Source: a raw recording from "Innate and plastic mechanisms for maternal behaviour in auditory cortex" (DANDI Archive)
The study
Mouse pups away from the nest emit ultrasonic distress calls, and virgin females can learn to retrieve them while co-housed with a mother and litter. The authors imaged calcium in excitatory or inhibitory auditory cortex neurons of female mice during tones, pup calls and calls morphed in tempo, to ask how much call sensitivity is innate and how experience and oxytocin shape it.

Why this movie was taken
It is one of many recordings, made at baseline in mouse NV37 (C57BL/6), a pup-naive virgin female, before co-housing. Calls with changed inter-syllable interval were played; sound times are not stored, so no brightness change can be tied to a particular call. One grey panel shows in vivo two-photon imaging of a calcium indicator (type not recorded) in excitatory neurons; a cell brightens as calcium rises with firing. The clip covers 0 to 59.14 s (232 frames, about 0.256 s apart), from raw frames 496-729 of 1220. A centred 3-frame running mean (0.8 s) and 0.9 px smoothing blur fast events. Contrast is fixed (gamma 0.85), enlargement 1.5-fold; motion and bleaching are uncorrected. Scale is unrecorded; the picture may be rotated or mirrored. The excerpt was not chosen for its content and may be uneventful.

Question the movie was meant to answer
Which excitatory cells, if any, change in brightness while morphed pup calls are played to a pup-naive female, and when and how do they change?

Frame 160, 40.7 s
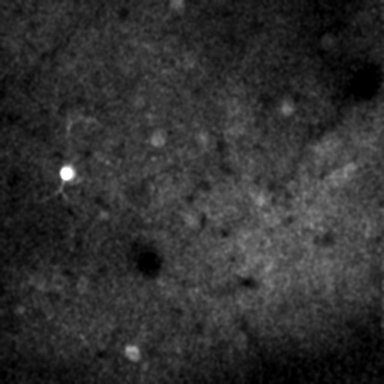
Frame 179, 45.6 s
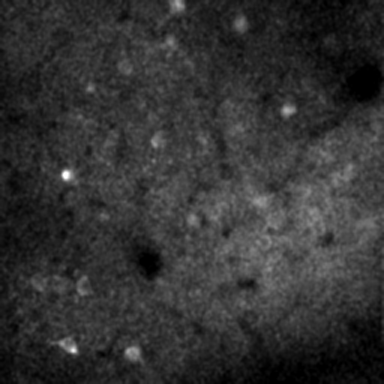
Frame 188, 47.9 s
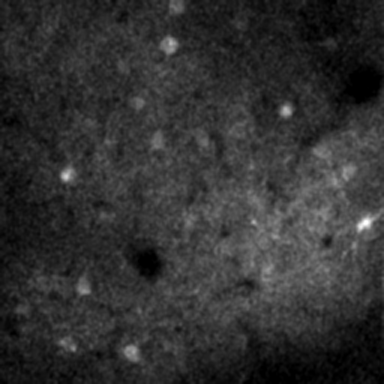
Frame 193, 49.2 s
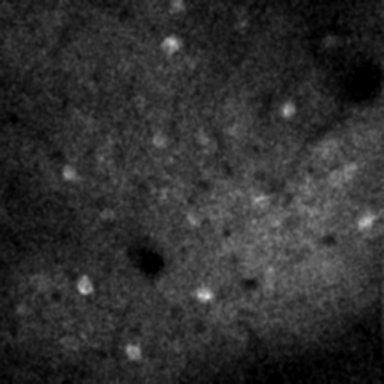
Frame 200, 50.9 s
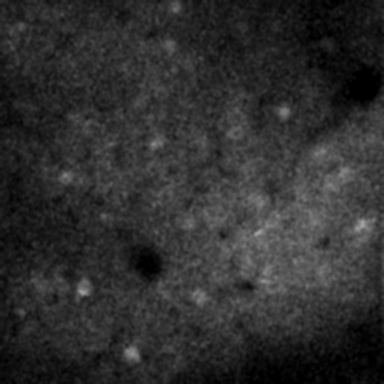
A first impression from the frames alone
The same four neurons appear to fire in the same order twice, about 11 s apart. Seen: the first neuron flares at about 40.5 s. The dark-gap soma rises from about 42.2 s, and the tapering and rimmed cells are bright at about 44-46 s. The first neuron flares again at about 51.7-52.2 s, the dark-gap soma rises from 53.3 s, and the tapering and rimmed cells brighten together at 56.6-57.1 s. The lags after the first neuron are similar both times: roughly 1.7 s, then 5-6 s. The notes timed these flares separately but did not compare their order. Inference: a repeated stimulus driving cells with different latencies, or an internally generated sequence. Against it: there are only two repeats. The flares near 3 and 29.4 s have no such sequence. The soma near the top edge fires at a different lag (44 versus 57.9 s), and the field-edge soma active at 47.6 s is not seen active again near 59 s.

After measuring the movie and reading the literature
Four-neuron firing order seen twice, not shown repeatable
Four brain cells in a mouse hearing pup calls lit up in roughly the same order twice in one minute, but this followed only 2 of the leading cell's 5 flares, and none of its 3 in another recording of the same cells, so a real repeating sequence is not shown.

Two tests that the claim needs cannot be run: aligning flares to sounds, whose times are not stored, and counting repeats over all 1220 raw frames. What follows rests on one minute of one recording and one more minute from the same cells.

The flares are real. After registration and neuropil subtraction they rise 0.6-2.4 times baseline and do not follow motion. The coarse order is real in both bouts: the first neuron at 40.3 and 51.9 s, the dark-gap soma about 2 s later, then the tapering and rimmed cells. It is looser than described. In the first bout the tapering cell flares at 43.9 and 45.6 s and the rimmed cell at 45.8 and 48.3 s; in the second each flares once, together, at 56.8 s. The best pairing still leaves mismatches of 0.4-0.7 s. Frame averaging blurs onsets by about half a second, but cannot create a 2-5 s order.

Does the first neuron lead a sequence? The ordered followers come after 2 of its 5 onsets here and 0 of 3 in rec_15980955, the same cells. There the dark-gap cell is nearly silent, so that movie tests the full motif weakly; the shorter order first, taper, rim appears at 1 of 3 onsets. Moving the tapering and rimmed cells together, the first neuron precedes them no more than chance allows (p=0.37-0.48 here, 0.37-0.55 over both movies).

Evidence on the other side must be stated. For exactly these four cells, shuffled timings rarely match as well at 0.7-1.3 s tolerance (p=0.004-0.009 with independent shifts; 0.04-0.06 with population timing kept), though commonly at 0.4 s (p=0.74, 0.52). The cells, bouts and tolerance were chosen after viewing. A test allowing for that choice was not significant with labels exchanged, but it could not detect planted four-cell repeats either (0 of 15), so it decides nothing.

The tapering and rimmed cells start together twice in each of the two movies, 4 of 6 and 4 of 7 onsets. Corrected over pairs this is p=0.004 with shifts and 0.054 with event times kept, and it depends on threshold: suggestive shared input, cause untested.

I infer a post-hoc alignment during a busy stretch (65%), with call-driven overlap the main rival (28%). The nearest paper opened, PMC3689151, found small sequences repeating about twice, but with millisecond precision and thousands of examples. Nothing here is established as new. The source paper could not be opened.

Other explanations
1. Repeated call presentations driving an overlapping set of cells: about 28%. For: clustered onsets; taper-rim co-onset; fixed-four p values. Against: no significant common period (best 14.2 s, p=0.26), though an irregular stimulus order would hide one; 5 s is long for a response to one short call, though each cell could follow a different call. Untested: sound times are not stored.
2. Internally generated seconds-long sequence: about 5%. For: order seen twice. Against: loose timing, 2 of 5 and 0 of 3 leader onsets, leader test p=0.37-0.48.
3. Processing or acquisition artefact: about 2%. Well-separated, differently shaped cells with their own time courses and no motion link. The 3-frame mean blurs onsets by about 0.4 s each side, so lags cannot be trusted below about half a second, and it could hide a mismatch or a match at that scale; it cannot make a 2-5 s order. The 5-frame mean in rec_15980955 (1.3 s) and different contrast weaken detection there. Excerpting matters most: 2 bouts come from 234 of 1220 raw frames. Very bright peaks saturate the display, which affects heights more than onsets.

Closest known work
Nearest: PMC3689151 (opened, passages): repeated multi-neuron sequences in hippocampal slices, mean 3.4 cells and 2.1 repeats. Same: small motif, about two repeats. Differs: millisecond precision, mean length 108 ms, 27,804 sequences in 9 videos with an event-exchange null; excess over chance fell as tolerated jitter grew. Left as new here: nothing established; at most a seconds-long motif with two loose repeats.
PMC6737089 (opened, passages): mouse A1 ensembles, ongoing and during sound, variable in size and dependent on temporal structure; no repeated order claimed in passages read.
PMC12685297 (opened, passages): says repeats of one sound activate differing auditory cortex ensembles.
PMC6968873 (opened, passages): spontaneous pairwise correlations in mouse auditory cortex over weeks.
PMC8387235 (opened, passages): pup-call responses in co-housed virgins by single units and photometry; no cell sequences in passages read.

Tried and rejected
- Common period across all onsets: none significant (p=0.26).
- General repeated-motif search: p=0.19, 0.32, 0.025 for three smoothings. The significant one is a 7-cell overlap at 7.7 s delay starting near 11.5 s, not the claimed bouts; the 0.19 one (5 cells, 10.8 s delay, from 42 s) overlaps the claimed stretch.
- Lagged correlations: first/dark-gap 1.8 s and first/taper 4.9 s with the first neuron leading, but first/rim peaks at 5.9 s with the rim leading the next flare, so direction is ambiguous with two bouts; r 0.27-0.54.
- Taper-rim co-onset as a finding in itself: 2 coincidences in each of 2 movies. Circular shift p=0.0007, 0.004 over pairs; label exchange 0.0025, 0.054 over pairs; p from <0.001 to 0.25 across thresholds. Suggestive only.
- My any-leader label-exchange test as evidence of chance: withdrawn, no power for four cells. The planted-repeat recovery of 300/300 shows only that the scorer finds a motif; the fixed-four exchange test flagged 15 of 15 planted repeats.
- Flare expected near 60 s: outside the clip. Other mice: these cells exist only in NV37.

